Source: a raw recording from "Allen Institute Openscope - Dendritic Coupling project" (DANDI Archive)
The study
Two depths of visual cortex are imaged at once in awake, head-fixed mice, free to run on a wheel, to ask how apical dendrites and cell bodies are coupled when visual input matches or violates learned patterns.

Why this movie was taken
It is one of many recordings in the collection, not chosen for its content, and may be uneventful. Male mouse 690226 (Cux2-CreERT2;Camk2a-tTA;Ai93, 163 days old), primary visual cortex; GCaMP6f in layer 2/3 pyramidal neurons, brighter when calcium rises with activity. Left panel: nominal depth 49 µm, aimed at apical dendrites, may include upper somata. Right panel: 180 µm, aimed at cell bodies. A bright cell can ghost at the same spot in the other panel. Two-photon, 9.5 Hz, 3 raw frames averaged per movie frame (160 frames, 0 to 50.11 s, about 0.3 s each), so fast events are blurred. Motion-corrected and denoised by the authors; fixed contrast set separately per panel, gamma 0.7; scale not recorded; orientation may be rotated or mirrored. Gabor sequences ('rotate' block) throughout: four 0.3 s images then 0.3 s blank, every 1.5 s. Surprise sequences 7.9 to 10.6 s and 30.4 to 36.1 s. Mean running speed about 0 (-1 to 1 cm/s).

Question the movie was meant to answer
Which structures in each plane change brightness, when, and does any change relate to the regular or surprise sequences or between planes?

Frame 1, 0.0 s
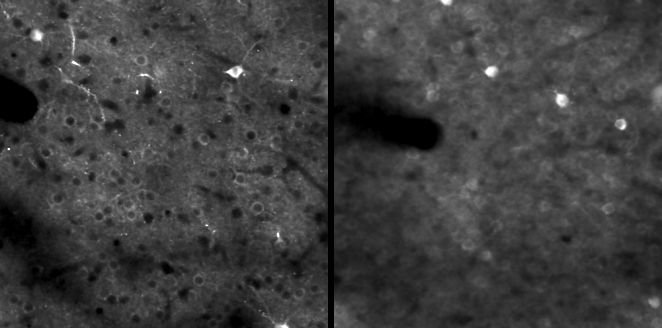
Layer 2/3 pyramidal neurons of visual cortex are being sampled at two depths. Their somata receive feedforward visual drive largely on basal and proximal dendrites, while apical tufts near the pia collect feedback and other long-range input. Spikes, and dendritic events driven by synapses or back-propagating spikes, admit calcium that GCaMP6f reports with a fast rise and a decay over hundreds of milliseconds. The repeating Gabor sequences let the circuit form expectations, and the surprise sequences test whether tufts and somata respond differently when these are broken.

At this moment most neurons look quiet: many somata in the shallow plane are dim rings, because the indicator fills cytoplasm and is largely excluded from the nucleus. These rings show the plane reaches upper layer 2, among thin beaded dendrites and fine neuropil. A few neurons stand out, including a shallow one with processes leaving its soma and several deeper somata, one still with a darker nucleus. They may be active or simply express more indicator; one frame cannot tell. The brightest central deep soma has a diffuse patch at the same position in the shallow plane, probably its ghost, so same-position matches need caution. The large dark gaps are probably blood vessels, which contain no indicator and shadow tissue beneath.

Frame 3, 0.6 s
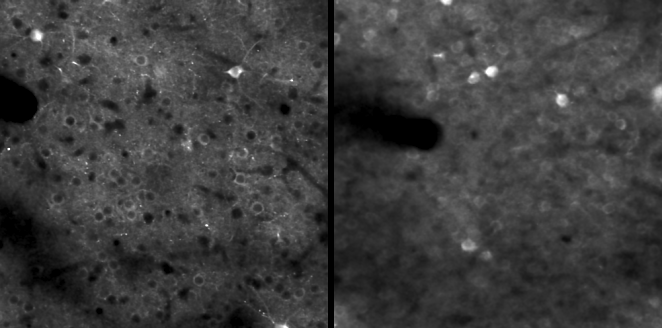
Active neurons are already turning over in the deeper plane. One soma with a dark nucleus fades to a dim ring within 0.6 s, and another near the far edge also dims. Meanwhile a neuron beside a persistently bright soma, one lower in the plane, another at the edge and a short process brighten stepwise. The earlier uncertainty can be narrowed: the fading ring-like soma was bright from activity, not just high expression. Its decline fits calcium clearance after spiking that began before the movie.

In the shallow plane, a straight dendrite and a beaded one dim along their visible lengths, as do other short processes, suggesting recovery from branch-wide calcium events. Back-propagating spikes or local dendritic spikes could both have caused these. A small neuropil patch brightens as they fade. Several bright somata stay nearly steady, so sustained firing or strong expression remains possible for them.

These are responses during regular Gabors, but less than one cycle cannot show stimulus locking or pair dendrites with somata.

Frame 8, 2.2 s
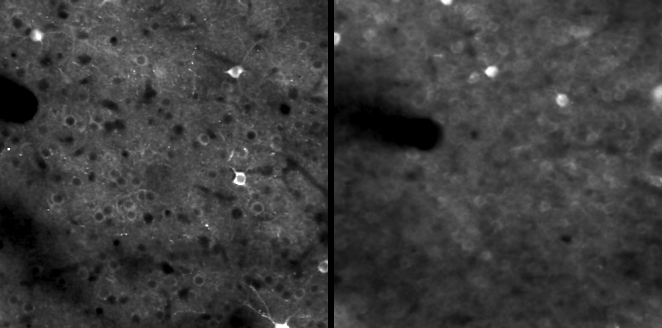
Activity shifts from one set of neurons to another. In the deeper plane, the neuron beside the persistently bright soma fades after about 0.9 s, as does the lower pair. A new neuron at the opposite edge switches on at 0.9 s, peaks at about 1.3 to 1.6 s and then declines, consistent with a brief burst followed by calcium clearance, while the edge neuron that rose earlier stays bright.

In the shallow plane, a dim ring-like neuron brightens slightly, then steeply by 2.2 s. Its nucleus stays darker, as expected for cytoplasmic GCaMP6f during new spiking. A short process just above it brightens too and may belong to it. At the lower edge, a soma and its attached dendrites brighten together from about 1.9 s, so calcium rises across this cell, probably through back-propagating spikes, though dendritic input could contribute. The shallow soma with processes was not simply steady: it and its dendrite brighten near 0.9 s, then relax.

The ring-like neuron has no deep partner. The lower-edge soma has a faint same-position rise in the deep plane, probably its ghost. The late onsets fall near a sequence start if the surprise times mark sequence boundaries, but one occurrence cannot establish locking.

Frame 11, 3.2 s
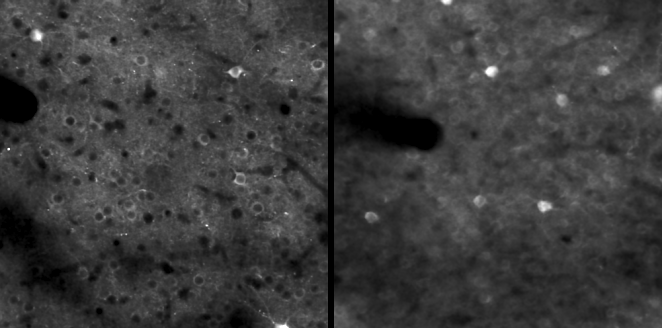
A new group of deep neurons begins firing as the shallow cells recover. Three well-separated deep somata brighten together at 2.8 s and all climb further by 3.2 s, when a fourth soma joins and a thin process nearby brightens. Such near-simultaneous onsets could reflect shared visual drive, recurrent excitation or chance. If sequences begin near 1.9 s, the first three onsets fall late in the regular sequence, but repeats must test this.

In deep cortex, another bright soma stays high through 2.5 s, then dims. The shallow ring-like neuron also fades, and the lower-edge cell loses its dendritic signal while its soma declines only partly, consistent with calcium clearance after brief bursts. A different shallow ring-like neuron lights up at 3.2 s.

An arched shallow dendrite flares at 2.5 s and is nearly gone by 3.2 s. It lies roughly over one newly active deep soma, but it fades while that soma rises, so neither ghosting nor simple back-propagation explains it, and continuity between them is not visible.

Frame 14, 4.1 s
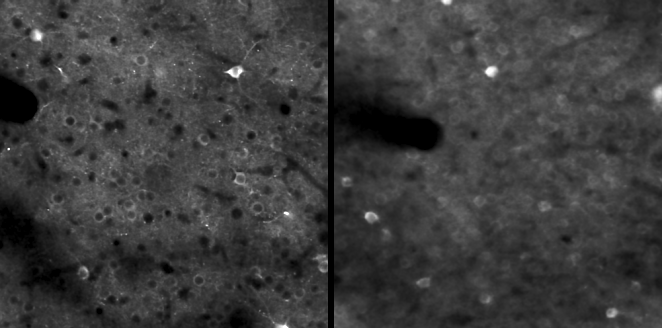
The ensemble turns over again. Of the four deep somata that fired late in the last sequence, three lose calcium from 3.5 s, while one climbs further to 3.8 to 4.1 s, so it fires across the sequence boundary. A mostly different set becomes active in both planes. In the shallow plane an edge soma and adjoining processes rise at 3.5 s and peak near 3.8 s. A ring-like neuron flares at 3.8 s with fine processes below it and is falling by 4.1 s, fitting a brief burst. The shallow soma with processes becomes active again at 3.8 s, its dendrite filling with calcium as its soma brightens, consistent with back-propagating spikes. By contrast, a thin process and the bright spot at its end light up at 4.1 s without a visible soma, so a local or out-of-plane source remains possible.

Several deep somata switch on between 3.8 and 4.1 s. One lies near a brightening shallow soma, but they are offset, so neither ghosting nor coupling is established. If a sequence began near 3.4 s, these are mostly early responses; the changing membership argues against one fixed ensemble repeating each cycle. The soma with processes, however, also rose about 0.5 s after a sequence start at 0.9 s, a first hint of a repeatable response.

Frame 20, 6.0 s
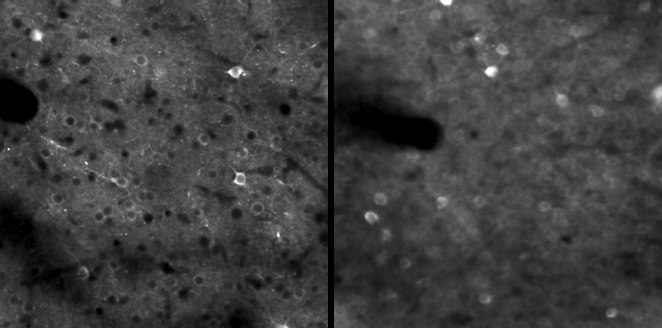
A shallow pyramidal neuron fires a strong burst: its ring-like soma and proximal dendrites brighten abruptly together at 5.0 s and peak near 5.4 s. The lower dendrite remains visible as the soma peaks, but the dendrites fade sooner than the soma by 6.0 s. Back-propagating spikes probably loaded both compartments, and thin dendrites generally clear calcium faster because of their high surface-to-volume ratio. No deep soma appears at this position, so ghosting is unlikely.

In the deep plane, somata that rose at 4.4 to 4.7 s lose calcium by 5.4 s, while one near the far edge peaks around 5.0 s. Several others brighten by 6.0 s, just as a beaded shallow dendrite reaching a ring-like soma, and other short processes, switch on. This coincidence may reflect shared input; no continuity between planes is visible.

If a sequence began near 4.9 s, the strong burst is early and the 6.0 s group late, so onsets still spread across the regular cycle.

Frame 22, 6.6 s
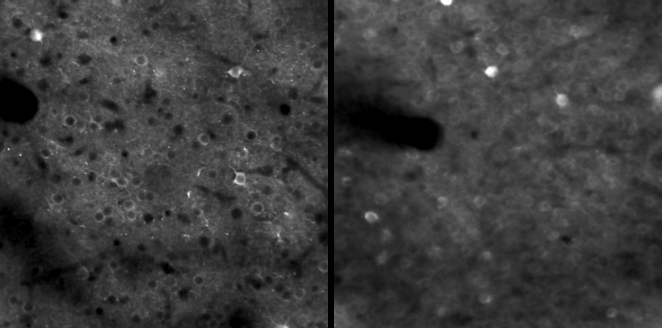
Most of the group active at 6.0 s is now recovering, while one deep neuron fires further. Its soma and short attached process brighten together to a peak at 6.3 s. By 6.6 s the process has faded more than the soma, repeating the earlier pattern and consistent with faster calcium clearance from a thin dendrite. Other deep somata dim, including the ring-like cell beside the persistently bright one, whose own signal barely changes.

In the shallow plane, the beaded dendrite and its ring-like soma hold their calcium through 6.3 s, then fall together by 6.6 s, as expected if spikes loaded both. Several separate short processes light up at 6.3 to 6.6 s with no visible soma of their own. They may be tuft branches of out-of-plane cells, driven by local input or back-propagating spikes.

If sequences start near 4.9 and 6.4 s, the recovery spans the blank and next onset, so reduced drive could contribute, but one cycle cannot show this.

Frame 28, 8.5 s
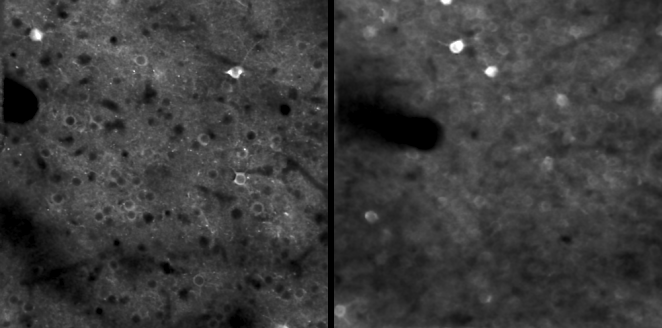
A deep neuron fires strongly early in the first surprise sequence. Its soma, a faint ring until then, brightens at 8.2 s and surges by 8.5 s, when a short process beside it also lights up. Spiking has probably loaded both, and no shallow soma at this position suggests a ghost. A second deep soma rises at 8.2 s, and a soma in the lower corner and the cell that had been fading since 6.6 s brighten at 8.5 s.

Just before the surprise window, at 7.6 s, a shallow ring-like soma flares, then declines through 8.5 s, while a few scattered deep somata rise and mostly fade by 8.2 s. At 7.9 s, separate short shallow processes near the large vessel flash and largely clear by 8.2 s, suggesting brief calcium entry in thin dendrites. The shallow soma with processes brightens at 6.9 to 7.2 s in the regular sequence and again at 8.5 s in the surprise one. Both onsets fall about 0.5 to 0.6 s after a presumed sequence start, like its rises at 0.9 and 3.8 s, so it probably responds to an early image whether or not the sequence is a surprise.

In a related Gabor design the altered image comes last (PMC10860604), so the other early responses may also precede the violation.

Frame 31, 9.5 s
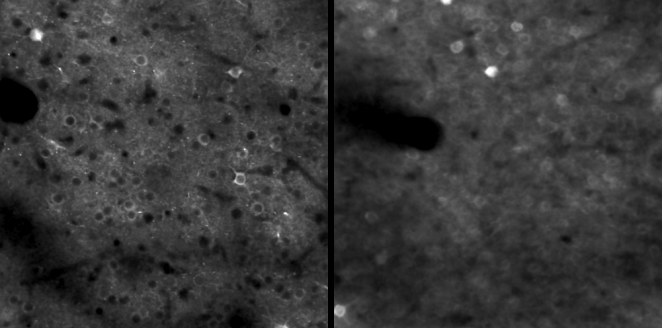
The strong deep burst from early in the surprise sequence is over: calcium clears steadily from its soma between 8.8 and 9.5 s, its darker nucleus reappears, and the attached process fades first. Firing passes to other deep neurons. The soma in the lower corner, which began to rise at 8.5 s, surges at 8.8 s with a short process, then declines by 9.5 s. A ring-like soma flares at 8.8 s and dims as a neighbour just above it brightens at 9.5 s; this could be recurrent excitation or simply separate tuning.

In the shallow plane, a small soma, a branch beside the large vessel and separate short processes farther away light up most clearly at 9.1 s, and several are fading by 9.5 s. The soma with processes loses calcium along with its dendrite. No newly active deep soma shares a position with these structures.

If the sequence began at 7.9 s, 8.8 to 9.1 s covers its last image, so a violation response is possible. Regular cycles at 3.2 and 6.0 s had similar late onsets, however, so nothing here is distinctively surprise-driven.

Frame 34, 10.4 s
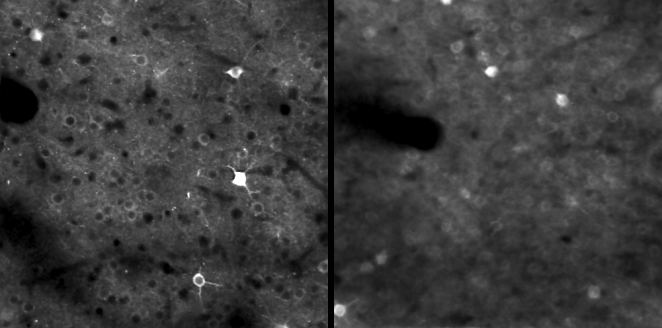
Shallow pyramidal neurons now fire strongly in the second surprise sequence. One climbs over several frames from 9.8 s, its dendrites filling with its soma, until by 10.4 s its darker nucleus is hidden, probably because the signal saturates the display. The gradual rise fits repeated spikes whose calcium accumulates faster than it clears. A lower soma stays a faint ring until 10.1 s, when its processes begin to show, then surges with them at 10.4 s; back-propagating spikes probably loaded both compartments. The shallow soma with processes rises with its dendrite from 10.1 s, about 0.7 s after the presumed sequence start, close to its timing in earlier sequences. A cell farther away flares at 10.1 s and is already recovering.

In the deep plane, one soma rises sharply at 10.1 s and remains active. The corner soma brightens again at 10.1 to 10.4 s, one cycle after its 8.5 to 8.8 s burst. Others brighten more weakly. None lies beneath the two strongest shallow cells, so ghosting is unlikely.

If this sequence began near 9.4 s, the strongest burst starts around its second image. It would therefore precede a last-image violation, though a carry-over from the first surprise remains possible.

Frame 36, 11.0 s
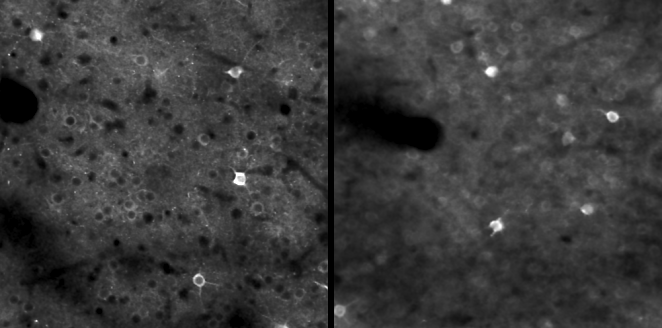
Several deep layer 2/3 neurons fire just as the second surprise sequence ends. A ring-like cell toward the far edge and a cell with several short dendrites go from faint outlines at 10.4 s to bright somata at 10.7 s. Their proximal processes brighten with them, as expected from spikes invading the dendrites. The multi-dendrite cell keeps rising to 11.0 s, a nearby soma levels off, and another brightens mainly at 11.0 s.

The earlier group recovers. The deep soma that surged at 10.1 s fades, and the strongest shallow cell loses calcium, its dendrites receding and its darker nucleus reappearing. A thin shallow dendrite at the edge lights up without a visible soma. A dim shallow ring almost above the last-rising deep soma stays unchanged, showing neither ghosting nor coupling.

If the last image spans about 10.3 to 10.6 s, the first onsets are well timed for a violation response. Regular cycles also recruited late groups, however, and the 11.0 s rise could reflect the next sequence.

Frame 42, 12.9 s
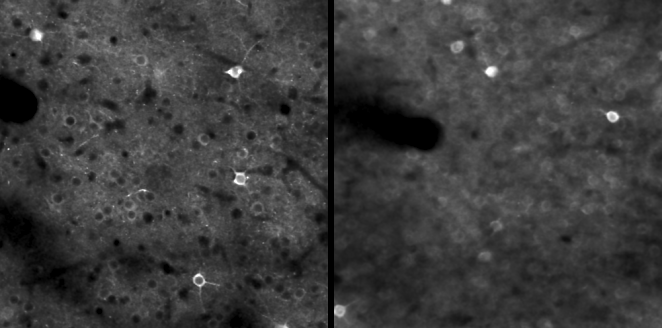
Recovery from the surprise-period bursts dominates until several neurons fire again in a regular sequence. The deep multi-dendrite cell and its neighbours lose calcium from 11.3 s, while the corner soma surges with its processes at 11.7 s, probably because spikes loaded both, then fades after 12.0 s. It is the third cycle in a row in which it fires, each time about 0.6 to 0.8 s after the presumed sequence start, and this one is not a surprise. A faint, soma-like patch appears at the same position in the shallow plane and follows this time course. It is probably a ghost, not coupling.

The two strongest shallow cells dim until about 12.6 s, then brighten together at 12.9 s. The shallow soma with processes, which also rose at 11.3 to 11.7 s, joins them as its dendrite fills. One deep soma dims to 12.0 s, then climbs to 12.9 s, suggesting renewed spiking. The arched shallow dendrite that flared at 2.5 s lights up again from 12.6 s, still without a visible soma.

If sequences began near 10.9 and 12.4 s, both rises of the soma with processes begin around the second image, as before, and the shared shallow onset falls there too. Repeat firing without surprise weakens a violation-specific explanation and favours shared visual drive, though internal drive remains possible.

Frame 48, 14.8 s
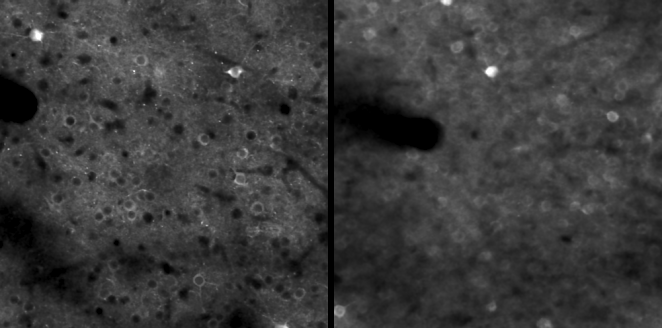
Deep neurons fire a new round of bursts while the shallow bursts end. The corner soma surges again with its process at 13.2 s, the fourth consecutive cycle in which it fires. If sequences began near 7.9, 9.4, 10.9 and 12.4 s, its onsets all fall around the third image, in surprise and regular sequences alike, which suggests image tuning. It keeps fading through 14.8 s, however, so it skips that phase of the next cycle. Its faint shallow counterpart again fades with it, supporting a ghost.

A deep soma already losing calcium brightens again at 13.9 s, probably from a second burst, then decays. Two touching deep somata also peak then, one starting at 13.6 s; shared input or mutual excitation could explain this.

In the shallow plane, the soma with processes dims first, then recovers some signal at 14.5 to 14.8 s, 0.6 to 0.9 s into the next sequence. The lower cell adds a small second burst at 13.6 s before it and the middle cell fade and their dendrites recede. The arched dendrite flares again at 13.9 to 14.2 s. Its onsets at 2.5, 12.6 and 13.9 s fall at different points in the sequence, so it shows no obvious locking.

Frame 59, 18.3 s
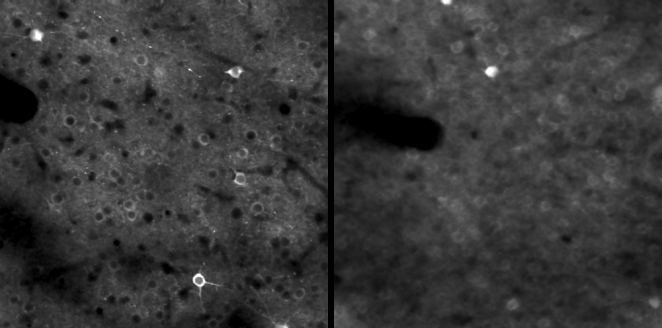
Three shallow layer 2/3 neurons that were co-active near 12.9 s fire again, after a lull through about 17.0 s. The soma with processes brightens with its dendrite from 17.3 s, as a ring-like cell below it brightens too. The lower neuron is still a faint ring at 17.6 s, but by 18.0 to 18.3 s its soma and proximal dendrites are strongly bright, consistent with a burst whose back-propagating spikes loaded both. None has a deep counterpart, which argues against ghosting. If a sequence began near 16.9 s, the first two rise around its second image, where the soma with processes has repeatedly risen before, and the lower cell about 1.1 s in. The same sequence therefore seems to drive them at different phases, and no surprise is needed.

Deep activity is sparse: earlier bursts clear, an edge soma stays active from 15.4 to 17.6 s before fading, and another lights up by 18.3 s. Cells begin new transients much less often than during the first 15 s. In the shallow plane, aligned beads light up by 15.4 s and partly persist, perhaps an axon or thin dendrite with repeated activity.

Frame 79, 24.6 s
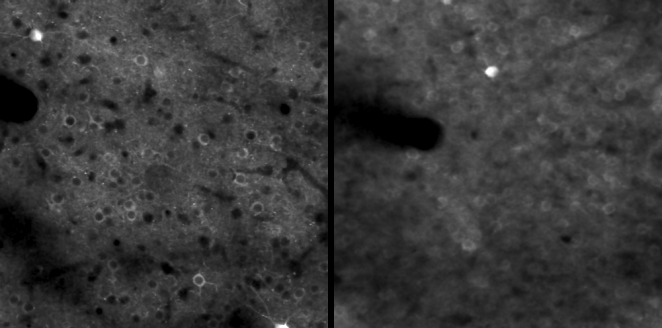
The same three shallow layer 2/3 neurons fire together once more during regular sequences, and another shallow cell bursts between their turns. All three have lost calcium by 19.2 s. The middle ring-like cell and the soma with processes rise again at 20.5 s; the lower cell follows at 20.8 s and peaks with its dendrites at 21.1 s as the middle one declines. This repeats the order seen at 17.3 to 18.0 s, two cycles later. The three are dim at 22.4 and 23.6 s, and the lower cell then fires without the others at 24.0 s. In a related design the mean Gabor orientation changes from sequence to sequence (PMC10860604), so shared orientation tuning could explain the skipped cycles; internal state is an alternative.

The lower-edge soma bursts with its dendrites at 19.5 to 19.9 s, while the trio is quiet, and again at 24.0 to 24.3 s, probably through back-propagating spikes.

A deep soma that was lit at 18.3 s fades, then weakly returns at 21.1 to 21.4 s, perhaps joining the trio across depths. Another deep soma fires at 22.7 s and declines. A deep edge soma that brightened several times up to 22.7 s then fades, as another brightens by 24.6 s with a diffuse strip beside it, possibly an out-of-focus process.

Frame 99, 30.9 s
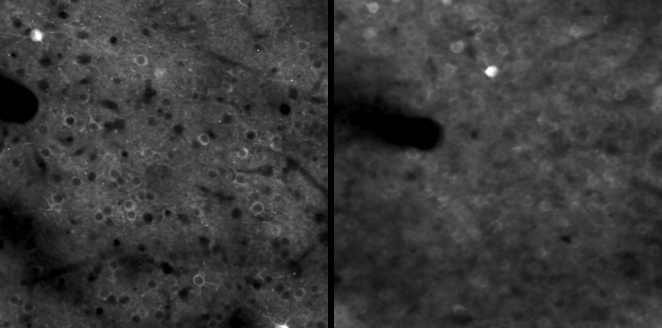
Two shallow pyramidal neurons burst in turn during regular sequences. The lower member of the earlier trio brightens strongly at 25.5 and 28.7 s, soma and short dendrites together, and is dim between. Back-propagating spikes probably loaded both compartments each time. If sequences began near 24.4 and 27.4 s, both bursts begin about 1.0 to 1.1 s in, like its onsets at 10.4, 18.0, 20.8 and 24.0 s. This suggests a loose preference for the late part of the sequence, with some cycles skipped.

While it is quiet, the lower-edge soma fires strongly from 26.8 to 27.4 s and its long dendrites fill with calcium. A same-position spot in the deep plane follows it and is probably a ghost. The arched dendrite also lights up at 26.8 s, peaks at 27.1 s and is almost gone by 28.0 s. Its visible stretch does not reach either bursting soma, so local input or a different cell's spikes could be its source.

In the deep plane, the soma with the diffuse strip quickly loses calcium. An upper soma flares at 28.0 s and is back near its resting brightness by 29.0 s; a corner soma is bright at 28.7 s. Another near the far edge jumps at 30.3 s and is already fading at 30.9 s. If the surprise sequence began at 30.4 s, this onset falls at or just before its start, too early for a violation response.

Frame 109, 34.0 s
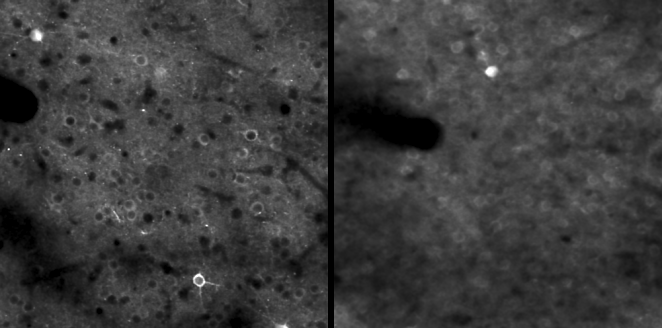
The shallow pyramidal neuron that burst twice during regular sequences fires again in the surprise block. Its soma and short dendrites brighten by 31.5 s, fade, brighten slightly again at 32.5 s, probably from a few more spikes, and are dim at 33.1 to 33.4 s. From 33.7 s they rise again and by 34.0 s surge much more strongly, probably as back-propagating spikes load both. If sequences began at 30.4 and 33.4 s, the first event is near a last image, but the larger one starts before its own sequence's last image, which argues against a simple violation response.

The lower-edge soma also brightens moderately at 31.2 and 32.8 s, about 0.8 to 0.9 s into two surprise sequences. A second shallow ring-like soma lights up by 34.0 s, with two short processes elsewhere. A process near the large vessel is bright at 33.1 s and gone by 34.0 s while the burst cell and the ring-like soma are quiet, so its calcium has a separate source.

Deep activity is weak and scattered: small rises appear at 31.5 to 31.8 s, one soma lights up only at 32.5 s, another at 33.4 s, and a patch above the persistently bright soma at 34.0 s. None lies beneath the bursting cell.

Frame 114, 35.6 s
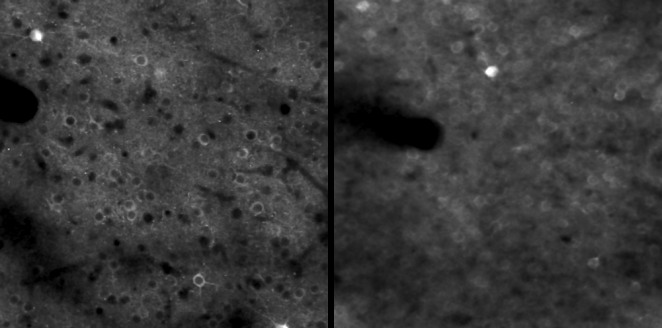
The strong shallow burst ends, and firing passes through deep neurons in small, brief turns. The bursting shallow cell loses most of its calcium between 34.0 and 34.7 s, as do the second ring-like soma and the two short processes. The burst cell rises only slightly again by 35.3 s, perhaps from a few spikes. The thin process below the large vessel that was bright at 33.1 s flares again at 34.7 s and is largely faded by 35.0 s, with no visible soma of its own. Two events one sequence apart hint at sequence-related drive but cannot establish it.

In the deep plane, two separated somata light up at 34.4 s. The patch above the persistently bright soma peaks at 34.7 s, as a lower-edge soma and a short process appear. A soma at the upper edge switches on at 35.0 s, a neighbour at 35.3 s, and two others by 35.6 s.

If sequences began at 33.4 and 34.9 s, the 34.4 s onsets fit the last image, so a violation response is possible. The 35.0 to 35.6 s onsets, however, precede the next last image. Their spread suggests varied tuning or ongoing activity rather than one synchronous surprise signal.

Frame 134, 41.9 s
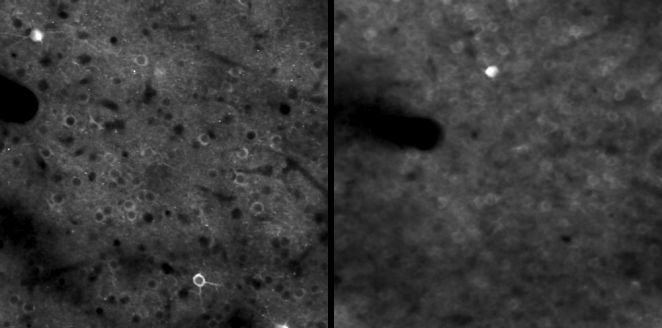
The recurrent shallow burst cell keeps firing after the surprise block ends, again as separate bursts. It is dim at 36.6 s, brightens at 36.9 s, surges at 37.5 to 37.8 s with its dendrites, is dim by 39.4 s and climbs again from 41.3 to 41.9 s. If regular sequences began at 36.4 and 40.9 s, it starts around the second image both times and gains further calcium about 1.0 to 1.1 s in. The late surge resembles its onsets at 25.5 and 28.4 s, but the earlier start and the skipped cycles rule out strict locking, and no surprise is needed.

The lower-edge soma brightens strongly at 37.2 s, about 0.8 s into the sequence, as a thin shallow dendrite elsewhere lights up. At 38.8 s the middle ring-like cell of the former trio brightens weakly with aligned dendrite segments beside it, while several scattered deep somata are active. All have faded by 39.7 s. None of the deep cells lies beneath that soma, so shared drive is possible but coupling is not shown.

A short deep process flares at 37.8 and 41.0 s, probably repeated firing by one cell. At 40.7 s a small branched shallow structure near the large vessel also brightens, then fades by 41.9 s.

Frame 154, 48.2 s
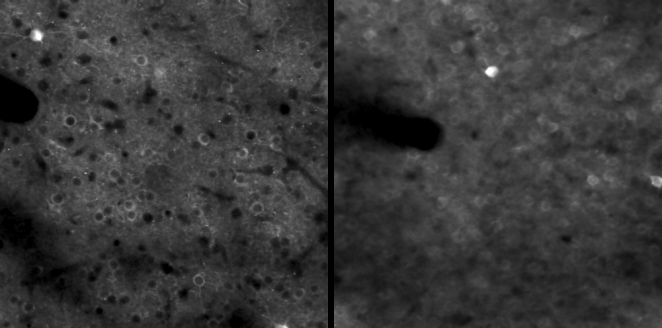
The recurrent shallow burst cell fires through more regular sequences, then falls quiet as a few deep neurons become active. Its soma and dendrites brighten in separate bursts rather than staying high: calcium peaks at 42.2 s, drops by 42.5 s, returns at 42.9 s, peaks again at 43.5 s and makes a smaller rise at 44.4 s. It brightens once more at 46.0 s and is a dim ring by 47.3 s. If sequences began at 42.4, 43.9 and 45.4 s, several of these rises start about 0.5 to 0.6 s in and another about 1.1 s in, so its phase preference is loose at best. The lower-edge soma fires separately at 45.4 s.

In the deep plane, a soma beside a small vessel is bright at 42.9 to 43.2 s and nearly gone by 44.1 s. An upper soma flares at 46.3 s, just after the shallow burst at 46.0 s, but at a different position. An edge soma starts rising at 47.3 s and is strongly bright with a short process by 48.2 s, when a second soma joins it. Neither has a matching bright shallow soma, and the shallow burst cell is quiet by then, so shared drive to the deep pair is possible but coupling across depths is not shown. No surprise is needed for any of this firing.

